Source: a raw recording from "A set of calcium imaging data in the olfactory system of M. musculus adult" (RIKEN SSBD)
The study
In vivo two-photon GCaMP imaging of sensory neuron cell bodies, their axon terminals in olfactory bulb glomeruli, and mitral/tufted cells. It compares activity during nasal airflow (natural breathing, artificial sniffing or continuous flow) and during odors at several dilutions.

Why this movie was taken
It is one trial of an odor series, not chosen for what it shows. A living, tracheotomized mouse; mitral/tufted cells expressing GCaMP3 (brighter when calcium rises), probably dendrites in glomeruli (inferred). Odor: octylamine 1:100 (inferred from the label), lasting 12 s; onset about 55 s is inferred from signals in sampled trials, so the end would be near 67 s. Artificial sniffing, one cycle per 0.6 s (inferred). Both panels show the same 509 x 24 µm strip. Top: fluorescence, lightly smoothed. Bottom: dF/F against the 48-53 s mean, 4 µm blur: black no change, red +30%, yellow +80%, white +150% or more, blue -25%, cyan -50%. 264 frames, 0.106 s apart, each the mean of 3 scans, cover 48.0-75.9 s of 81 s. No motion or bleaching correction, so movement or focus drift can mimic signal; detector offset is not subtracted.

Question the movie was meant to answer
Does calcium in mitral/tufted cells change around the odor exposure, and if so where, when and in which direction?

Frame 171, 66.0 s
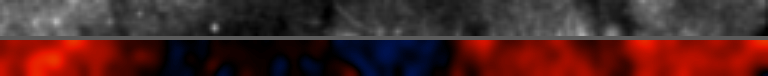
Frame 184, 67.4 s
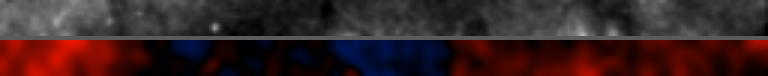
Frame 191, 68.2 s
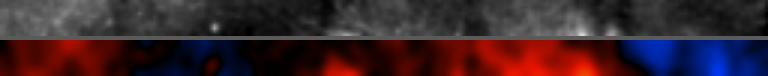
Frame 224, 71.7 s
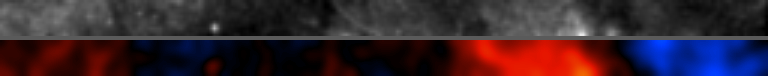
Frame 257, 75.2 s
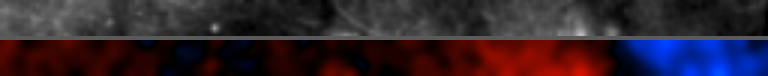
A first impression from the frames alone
The deficit may be the exposed airflow-free calcium floor rather than active suppression. Seen (values from the notes): calcium goes from about +8% at 67.4 s through about 0 at 67.6 s to -12% at 68.2 s, then levels near -17%. These points fit roughly one exponential with a time constant near 0.5 s. Inference: this looks like input stopping at once, with passive decay to a floor. With that decay, 13% pulses every 0.6 s would hold mean fluorescence roughly 11-19% above the floor, depending on rise time, which is close to the deficit. The pre-odor 'baseline' would then contain sniff-driven calcium, and a negative dF/F would mean lost airflow drive without requiring added inhibition. This estimate is rough and uses few points.

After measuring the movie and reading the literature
Odor leaves one glomerulus blind to airflow
In 4 of 4 repeats in one field of one mouse, a patch of smell-relay cells stops following artificial sniffs as soon as a 12-second odor ends, and its calcium coasts to a low level roughly as expected if its earlier sniff pulses were switched off, while a nearby patch shows the sniff rhythm.

What cannot be tested comes first: no movie here stops the airflow without odor, and none I opened records the sensory axons of this glomerulus. Everything below concerns one glomerulus in one mouse, four trials.

Before odor, the glomerulus at the right end of the strip brightens and dims by 13-14% peak to peak with every 0.6-s artificial sniff. Octylamine excites it strongly. After the last odor sniff, near 67 s, calcium falls with tau about 0.4 s (0.31-0.42 s across trials) to 17-23% below the pre-odor mean, and the sniff rhythm is at least 95% gone, in 4 of 4 trials. One trial, the main movie, has a small slow tail. The reader's observation is confirmed.

The first reader proposed that this deficit is the floor under the pre-odor pulses. The pulses are large enough: with tau 0.25 s, pre-odor cycles predict -18 to -20%, and all four observed floors lie inside the 95% range. But with the taus actually fitted at offset the predicted floor, -25 to -29%, is too deep in 4 of 4 trials, and a non-negative-drive model also prefers deeper floors. Late-odor cycles reach the observed floor at the fitted tau but not at 0.30 s. So the size is right to within about a third of the deficit or better at tau 0.25-0.30, and not exact; residual drive, slow odor clearance or a nonlinear indicator could explain the mismatch. Support also comes from space: pixels with larger pre-odor sniff signals show larger deficits (r 0.81-0.90), beyond brightness, and two glomeruli almost without pre-odor rhythm show none. I put the floor reading at about 70%.

One phrase must change. The floor is not airflow-free. After offset the centre glomerulus carries a weak rhythm at 1.66-1.70 Hz in 4 of 4 trials, and the adjacent glomerulus also oscillates, less regularly and with a phase shift. The sniffs still arrive; this glomerulus no longer answers.

Why it stops answering is inference. A silenced cell reaches the same floor whether its input adapts or inhibition holds it. I favour reduced input (55%), because suppressed mitral/tufted calcium nearly always accompanies reduced glutamate (PMC8059884); inhibition or intrinsic adaptation stays at 35%.

The nearest paper opened, PMC13066794, already reports persistent post-odor suppression of excited mitral/tufted glomeruli. PMC6597857 shows that negative signals need ongoing activity. What remains is the link between the deficit and a sniff response lost at once: a new case of a known kind. The source paper could not be read and may plot these traces.

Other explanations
1. Adapted or reduced sensory input removes the airflow response, then near-passive decay (inferred, 55%). For: immediate loss, steady decline during odor, no recovery in 8 s; suppressive M/T calcium nearly always comes with reduced glutamate (PMC8059884). Against: no input recorded; odor sniffs still evoke large pulses to the end.
2. Inhibition or intrinsic adaptation silences M/T cells despite continuing input (35%). For: persistent post-odor M/T suppression argued not to be solely sensory (PMC13066794); neighbour rises while this one is silent. The fall cannot separate 1 from 2, because decay of indicator and calcium limits it, and silence gives the same floor.
3. Sniff airflow stopped at offset (less than 3%). Against: 1.66-1.70 Hz peak in the centre glomerulus at 69-76 s, amplitude 0.024-0.033, 4 of 4. The adjacent glomerulus also oscillates, but less cleanly: peaks 1.54-1.76 Hz except 1.18 Hz in one window of the main movie, with phase shifts of roughly 100-140 degrees at 72.5-76 s.
4. Focus drift, bleaching, detector (less than 3%). Against: one territory, 4 of 4, each movie starts with a pulsing baseline, dark strip 0.052-0.055. Drift of 0.6-0.9 um in x is real but small.
5. Incomplete loss, i.e. some residual tonic drive at the plateau (about 30%). For: observed floor is shallower than predicted at fitted tau, 4 of 4.
6. Additional tonic drive lost (about 15%). Trial 1 has the deepest floor for a similar pulse size; the model does not require it.

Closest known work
Nearest: PMC13066794 (opened): awake mouse M/T glomeruli, GCaMP6f; odor-excited glomeruli are suppressed after offset and the pattern persists. Same: persistent post-odor suppression of an excited glomerulus. Left as new: loss of the sniff-by-sniff response in that glomerulus within one cycle, and the deficit scaling with it; the passages read do not resolve sniff cycles or test a floor.
PMC6597857 (opened): artificial inhalation; GCaMP6f decreases visible only when ongoing activity is high enough. Same logic; differs in being suppression by inhaled odor, not a plateau after offset.
PMC8059884 (opened): suppressive M/T calcium nearly always with lower glutamate. Differs: mostly during odor.
PMC7378796 (opened): baseline sniff-locking of sensory terminals and M/T calcium, at least partly mechanosensory. Differs: no deficit after odor.
PMC3610170 (opened): clean-air sniff bursts raise M/T fluorescence. Differs: no post-odor floor.
PMC4585128 (not opened, abstract): habituation after 30 s odor reflects reduced peripheral input; supports rival 1.

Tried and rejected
Exact passive-decay prediction: rejected at the fitted tau in 4 of 4 trials (floor too deep), accepted at tau 0.25 in 4 of 4. Non-negative-drive fit: observed floor tolerable but not preferred. Late-odor check: agrees only at the fitted tau. Two-exponential fits: collapse to one exponential in trials 1 and 2, nearly so in trial 4; main gains a slow tail. Sniff stopped: rejected. Deficit only a brightness effect: not supported, partial r 0.59-0.75.
Could processing have produced it? Bottom-panel dF/F uses the 48-53 s mean, so the sign is relative to a pulsing baseline; that is the point of the finding. The fall and lost rhythm are also in the raw top panel. Three-scan averaging (0.106 s) lowers the sniff fundamental by only about 5% and was corrected, but blurs pulse shape. Blur mixes neighbouring pixels, so pixel correlations are not independent samples. Offset: the same deficit reads -42 to -54% in the top panel (display black subtracted) and -16 to -23% in the bottom; neither is a true dF/F, but pulse-to-deficit ratios do not depend on it. The excerpt ends at 75.9 s, so recovery is unseen. Lateral motion: spot moves only 0.06-0.13 px with sniffs and sniff phase is uniform in the territory (SD 5-7 degrees).

